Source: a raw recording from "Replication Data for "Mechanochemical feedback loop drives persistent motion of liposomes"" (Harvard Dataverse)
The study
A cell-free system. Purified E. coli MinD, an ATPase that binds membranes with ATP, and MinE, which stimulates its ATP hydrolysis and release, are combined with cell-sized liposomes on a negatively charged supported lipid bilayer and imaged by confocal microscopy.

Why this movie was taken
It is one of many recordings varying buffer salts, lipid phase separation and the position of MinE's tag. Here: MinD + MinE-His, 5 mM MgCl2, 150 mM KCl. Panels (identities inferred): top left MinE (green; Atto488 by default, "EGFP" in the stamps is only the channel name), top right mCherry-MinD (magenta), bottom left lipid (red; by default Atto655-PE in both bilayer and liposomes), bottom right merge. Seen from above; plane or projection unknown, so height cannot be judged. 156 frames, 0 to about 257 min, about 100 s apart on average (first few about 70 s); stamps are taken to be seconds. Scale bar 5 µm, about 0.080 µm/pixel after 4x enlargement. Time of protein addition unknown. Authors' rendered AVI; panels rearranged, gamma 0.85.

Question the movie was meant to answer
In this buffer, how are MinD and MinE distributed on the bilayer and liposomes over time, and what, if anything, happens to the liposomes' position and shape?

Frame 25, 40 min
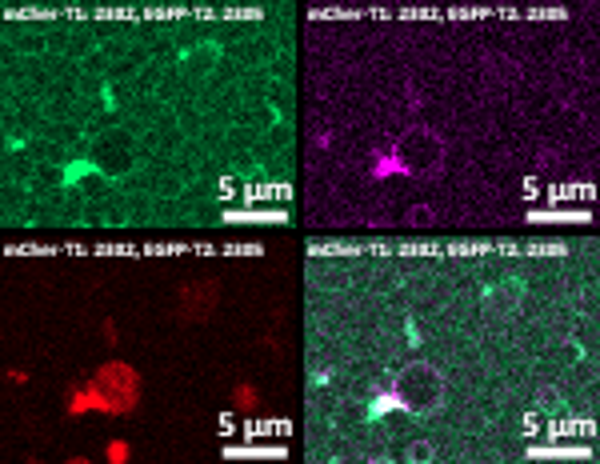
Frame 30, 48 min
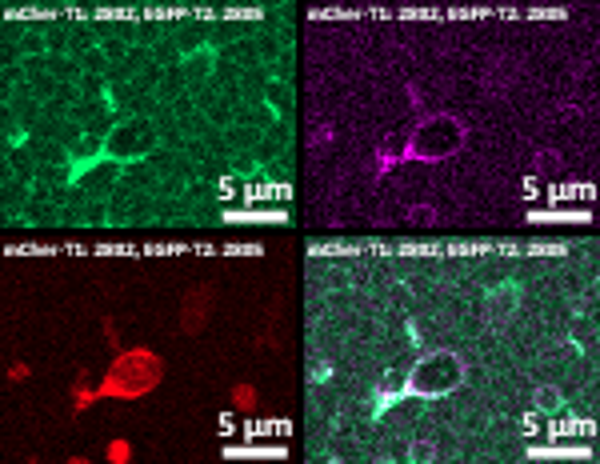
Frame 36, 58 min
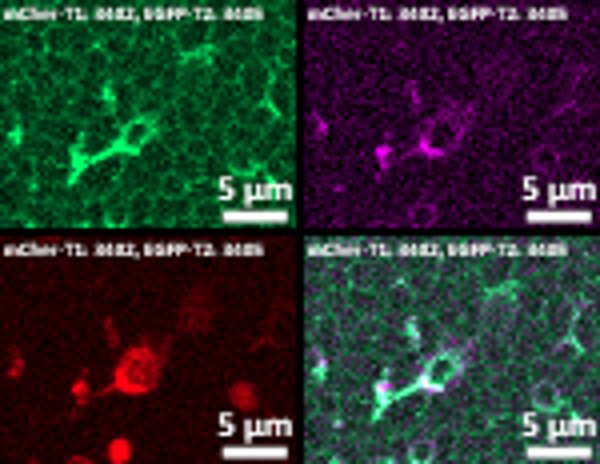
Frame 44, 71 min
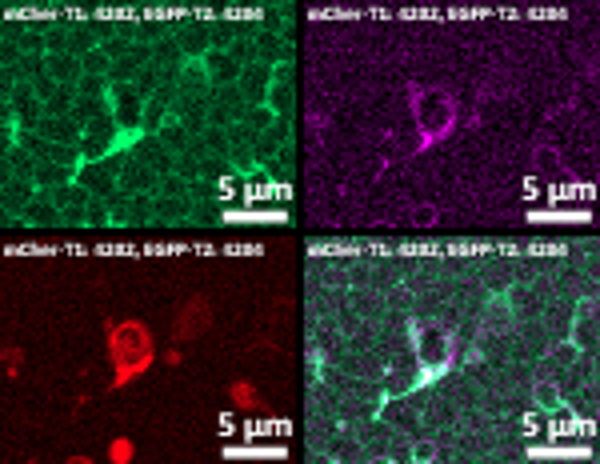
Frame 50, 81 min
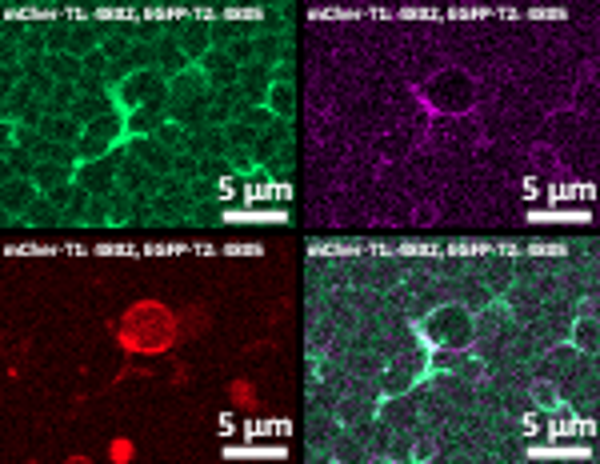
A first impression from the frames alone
A second liposome shifts toward the moving one, touches it, and fades against its side. Seen in frames: the dim lipid disc shifts by roughly 2 to 3 µm between 0 and about 80 min (rough estimate from the close-ups; its edges are diffuse), toward the position the body reaches. It then appears as a halo against the body's far side from about 80 to 124 min and is hard to see by about 146 to 164 min. Several other neighbours do not make this shift, so the summary's statement that most neighbours stay put needs this exception. Where the halo fades, the body later becomes lemon-shaped and gains a bright lipid spot. Inference: the two liposomes may be drawn together, may adhere, or may partly fuse; drift, tilt or bleaching of an out-of-focus vesicle are alternatives.

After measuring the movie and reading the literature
A second liposome creeps until two liposomes meet
In one recording, a faint second lipid bubble, with bacterial MinE protein gathered along its rear edge, crept about 3 µm before a larger moving bubble reached it, and from above the two then stayed overlapped; whether they touched, stuck or merged cannot be told.

Three tests limit this report. Summed lipid cannot exclude transfer. MinE strength does not predict speed. No control, z-stack or second lipid colour is available to test cause or touching. The finding rests on one dim liposome in 1 of 4 movies.

Within that limit, the first reader's shift is real. The dim liposome moves 2.8 µm between frames 6 and 45, while its neighbours move 0.6 µm or less. It starts while the large liposome is still at its place, with 10.8 µm between their edges, and keeps to 45-60 nm/min without speeding up as the gap closes. Attraction is therefore disfavoured, although one pair cannot rule it out.

The stills missed that MinE gathers on this liposome. From about frame 24 the band lies 162-177 degrees from the direction of travel and follows it. Fig-1 also shows a mover with MinE behind it. The simplest reading is a second, slower Min-driven mover. Three measurements weaken it. Motion begins while MinE is weak. The speed does not rise with the band. The bottom liposome has an equally one-sided band but moves only about 0.3 µm, away from its MinE side. I put self-driven motion at about 55%.

The two outlines meet at frames 46-50. The far edge then holds until about frame 70 and retreats slowly, with no jump. Lipid brightness holds through frame 81 while the visible area shrinks, so the early "fading" is mostly overlap. MinD signal and an edge persist to the end. Total lipid falls by 115k units, three times the disc's own 34-39k, so it cannot show whether lipid passed to the body. The body brightens on the side facing the disc by about the disc's own brightness, as overlap predicts, but transfer or tilt would look alike. The bright spot at frames 106-110 is unexplained.

Could the data processing have produced this? The movie is a rendered, enlarged crop of unknown plane or projection. That cannot make one object move against fixed neighbours, but it can make two liposomes at different heights look as if they touch, and focus change could alter size and brightness. Averaging of up to five frames blurs the time of meeting.

No second case was found in 3 other movies; in one, the body meets an almost static vesicle. The dataset title already announces liposome motion; the paper itself could not be opened. PMC7986748, the nearest paper opened, reports that this buffer promotes membrane adhesion. What is left as new is the meeting of two movers, once.

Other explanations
1. Settling, rolling or tilt of a vesicle partly out of focus, with MinE merely collecting behind. For: fitted radius falls from 25 to 20 px and brightness rises early; motion precedes strong MinE. Against: 2.8 µm of steady motion over more than an hour. About 20%.
2. Pulling by the lipid dot at its edge or by membrane threads. For: a dot lies at its left edge until about frame 24, and a spike and blob from the body appear nearby at frames 36-44. Against: motion goes on without the dot and starts before the spike. About 12%.
3. Attraction to the body. For: heading within 13-43 degrees of it. Against: starts at 10.8 µm, does not speed up. One pair cannot separate this from a chance heading. About 10%.
4. Field drift. Against: neighbours move 0.6 µm or less. <3%.
Separate question, after meeting: simple overlap or adhesion about 75%; fusion or substantial lipid transfer about 20%. For transfer: edge retreat, a brighter near side, the bright spot. Against: no sudden loss, and edge and MinD persist. The lipid sum cannot decide. Bleaching alone: unlikely, static liposome <10% over frames 52-110.

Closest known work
PMC7986748 (opened, passages read) is the nearest paper opened: Min oscillations spread and deform flat vesicles on a bilayer, and 150 mM KCl with 5 mM MgCl2 is said to promote membrane adhesion. Same: proteins, buffer salts, a reason for membranes to stick. Differs: flat vesicle stacks, not two separate liposomes that meet.
Source paper (not opened; record read): persistent liposome motion. What may be new against these is only the meeting of two moving liposomes, in one case.
PMC6823393 (not opened; abstract opening): Min proteins made inside liposomes deform them; no crawling pair.
PMC9214524 (not opened; abstract opening): self-propelled droplets repelled by each other's chemical trails; meetings of active objects, but no Min proteins.

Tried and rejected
Field drift. Bleaching as the main cause. Attraction: disfavoured by speed against gap. Fusion by summed lipid: test failed for lack of power, so dropped as evidence. MinE strength as predictor of speed: came out negative. Disc-fit positions after frame 48 and body area before frame 46 are unreliable. No duplicate frames; the one large frame-to-frame change (frame 45) coincides with the body's fast move, and a field shift at frames 113-116 comes after the main events. MinE sectors of the right vesicle are partly hidden by the scale bar.

